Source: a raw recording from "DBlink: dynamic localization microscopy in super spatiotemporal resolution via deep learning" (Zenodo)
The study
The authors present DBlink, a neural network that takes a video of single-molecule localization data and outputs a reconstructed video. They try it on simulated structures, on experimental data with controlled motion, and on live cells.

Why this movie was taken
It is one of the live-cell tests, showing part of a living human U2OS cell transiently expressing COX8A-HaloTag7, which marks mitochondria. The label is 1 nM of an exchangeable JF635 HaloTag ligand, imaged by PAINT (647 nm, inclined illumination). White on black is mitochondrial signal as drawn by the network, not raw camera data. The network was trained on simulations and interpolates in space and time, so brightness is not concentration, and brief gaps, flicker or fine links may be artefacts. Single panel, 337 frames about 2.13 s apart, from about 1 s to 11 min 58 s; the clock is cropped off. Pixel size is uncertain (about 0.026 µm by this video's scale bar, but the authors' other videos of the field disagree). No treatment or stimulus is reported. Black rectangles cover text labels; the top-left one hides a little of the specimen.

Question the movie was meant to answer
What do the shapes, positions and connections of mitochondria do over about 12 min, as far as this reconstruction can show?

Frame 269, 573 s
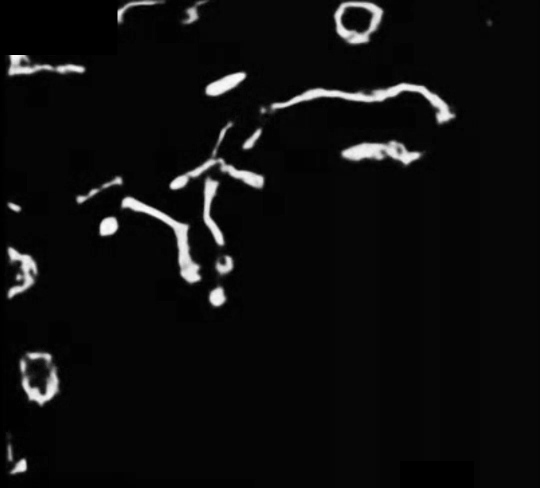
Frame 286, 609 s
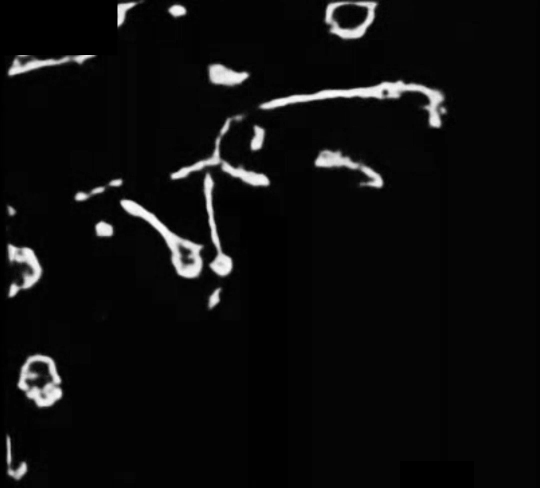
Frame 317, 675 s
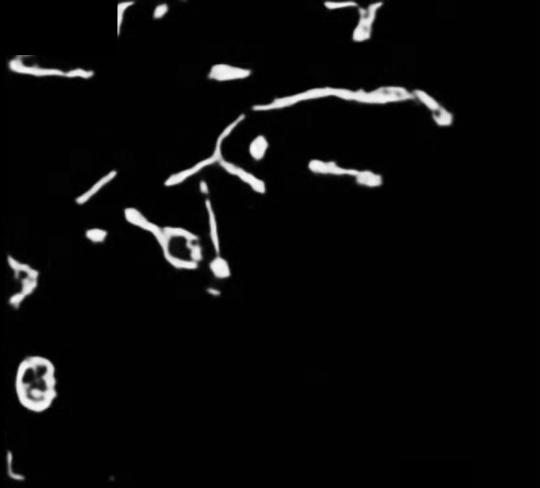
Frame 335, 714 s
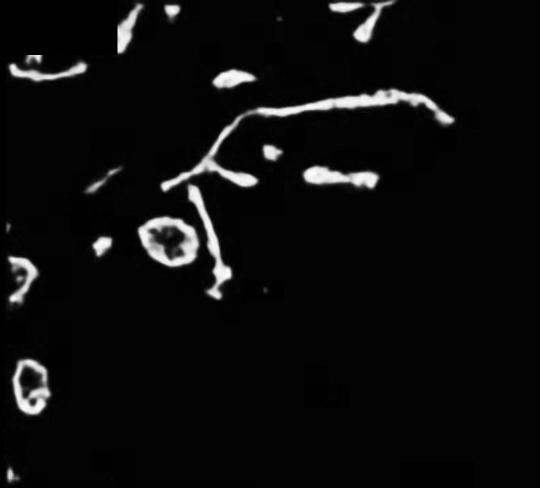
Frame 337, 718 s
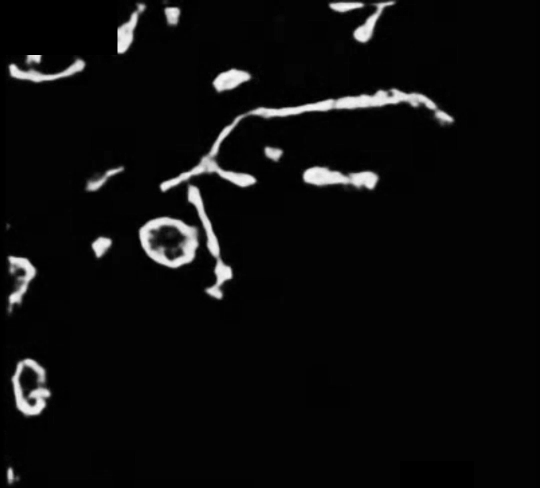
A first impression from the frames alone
A tubule end turns into a loop, consumes its own stem and closes into a new ring. Seen: after the split, the bent arm becomes a small looped end by about 594 s, the hole enlarges through 675-697 s while the stem shortens, and by 714 s a closed ring without a stem remains, its interior still frayed. Thus a mitochondrion derived from a ring makes a ring again within about 150 s. Inference: either the tip curls and fuses with its own shaft and slides along it, or the tubule rounds into a flattened sac or sphere labelled at its rim, drawing in stem membrane. The two predict different topology; the movie does not decide.

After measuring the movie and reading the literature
A mitochondrial tubule end swells into a ring
In one event in one living human cell, a piece of a broken ring-shaped mitochondrion opened a hole near one end and, over about 130 seconds, lost its tail to become a ring-shaped outline again; similar club-to-ring changes are already known in mitochondria treated to lose their voltage.

Two needed tests cannot be run here: whether the hole holds cytosol, and whether imaging light caused the change. The evidence is one complete event in one cell.

The event is there in the reconstruction. After the large ring of this U2OS cell breaks open, one arm is cut free at about frame 266 as a bent tubule with a broad end. A slit opens in that broad part at frames 272-276, a closed loop on a stem is present by about 594 s, and by about 714 s the stem has gone. The long axis falls from 111 to 62 px and the hole grows from 0 to 771 px2. 'Consumes its own stem' is true only overall: the hole first grows with no stem loss, and later the stem shortens with almost no hole growth. White area also rises by up to 27%, unexplained.

No tip is followed round to its own shaft. The end was already a bulb with a pinhole a minute or more earlier. I tested the first reader's length-versus-area idea and calibrated it on synthetic shapes. A disc keeping the tube's membrane should measure 36, 42, 46 and 52 px as its stem goes from 72 to 0 px; a curled tube 31, 38, 44 and 54. The object measured 35, 41, 46.5 and 53. That favours a disc slightly. The time trends of length and area do not: they lie between the two models. A round balloon, at 26 to 37 px, is disfavoured. I put shortening with flattening at about 55%, self-fusion at about 27%.

Rendering is a serious caution. All 516 object-frames wider than 24 px are hollow, from only five tracks, with rims near 10 px. A disc, cup or sphere could be drawn as a ring by label geometry or by the network. The ER movie's broad areas are filled at a lenient threshold but break up at a strict one, so they do not exclude this. The final closure lies in the last few frames, where a bidirectional network is weakest.

A left-edge club gives one partial repeat, and two rings convert the other way. The other movies contain no mitochondria.

The sequence is largely known: Miyazono and colleagues filmed CCCP-treated mitochondria whose end expands while the tubule shortens, and found discs and vases, with 1% true holes (PMC5762872). What is left is a single case, without reported treatment, of a former ring regaining a ring outline.

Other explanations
Self-fusion loop, about 27%: the distal end folds back, or the stub left at the elbow meets the notched tip, making a true hole at frames 274-279, and the junction slides along the stem. For: the open notch closes as the hole appears; line length and width are flat after opening; the time trend is at least as close to this as to a disc. Against: no separate tip followed round; earlier pinhole bulb; the loop is 3-4 px too wide for its stem at most stages.
Edge-drawing by the label or network, about 13% as the main reason for the ring, and likely to contribute in any case: 516 of 516 object-frames wider than 24 px are hollow (all frames), but they come from only 5 tracks and are not independent; white is never thicker than 22.8 px in the sampled frames and rims are about 10 px. The ER control is ambiguous: broad filled areas reach 7.5 line widths at threshold 90 but only 3 at 140-160, so they are dim meshes, and the ER network may differ. A solid sphere or cup could be drawn as a ring. This does not explain the shortening.
Tilt only, under 5%: does not shorten the long axis by 45% while widening 2.5-fold; may contribute to the abrupt opening.
Second mitochondrion arriving, under 5%: none seen, but white area rises by up to 27% and depth is not imaged.
End-of-recording error could distort the last few frames, including the final closure; the loop and most stem loss precede it.

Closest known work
Nearest: PMC5762872 (opened), Miyazono 2018: after CCCP, the head, tail or middle of a mitochondrion expands, 'the tubular region tended to shorten', and a ring-looking body grows within minutes without fission or fusion; FIB-SEM shows discs, cups and vases, only 1% perforated. Same: end bulb, growing ring, stem taken in, time scale. Left as new: only that no treatment is reported and that the object was itself part of an earlier ring.
PMC12211560 (opened): tubule-to-sphere transitions in STED photodamage with cristae loss and no fission; no ring history.
PMC10691360 (opened): photo-oxidation gives shortening, swelling and 'lasso' protrusions in HeLa; not this ring closure.
PMC9912333 (opened): Cox8A-HaloTag7 with exchangeable ligands as an inner-membrane/matrix label in U2OS; no ring conversion in passages read.
PMC4247758 (not opened): mitochondrial spheroids, abstract opening only.
Self-fusion donuts (Liu and Hajnoczky 2011; Long 2015) are cited inside PMC5762872; not opened.

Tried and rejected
Length-versus-area test: run at three thresholds (the printout for 130 was cut off after frame 290) and calibrated on synthetic shapes. The final ring cannot separate disc from curled tube (52 against 54 px). Intermediate sizes favour a disc; time trends lie between the two. My earlier statement that the numbers cannot distinguish them at all is replaced by this.
Strict coupling of stem loss to hole growth: rejected for frames 276-291 and 309-324.
Brightness in the hole as a test for a membrane floor: not used, since output is not concentration and the new hole is still frayed.
ER movie as proof that the network can draw solid areas: weakened, because the areas break up at stricter thresholds.
Left-edge repeat after frame 84: not measurable, object breaks and is clipped.
Ten literature searches found no paper on ring-tubule-ring cycling; a limited search of openly licensed text, not proof of absence.

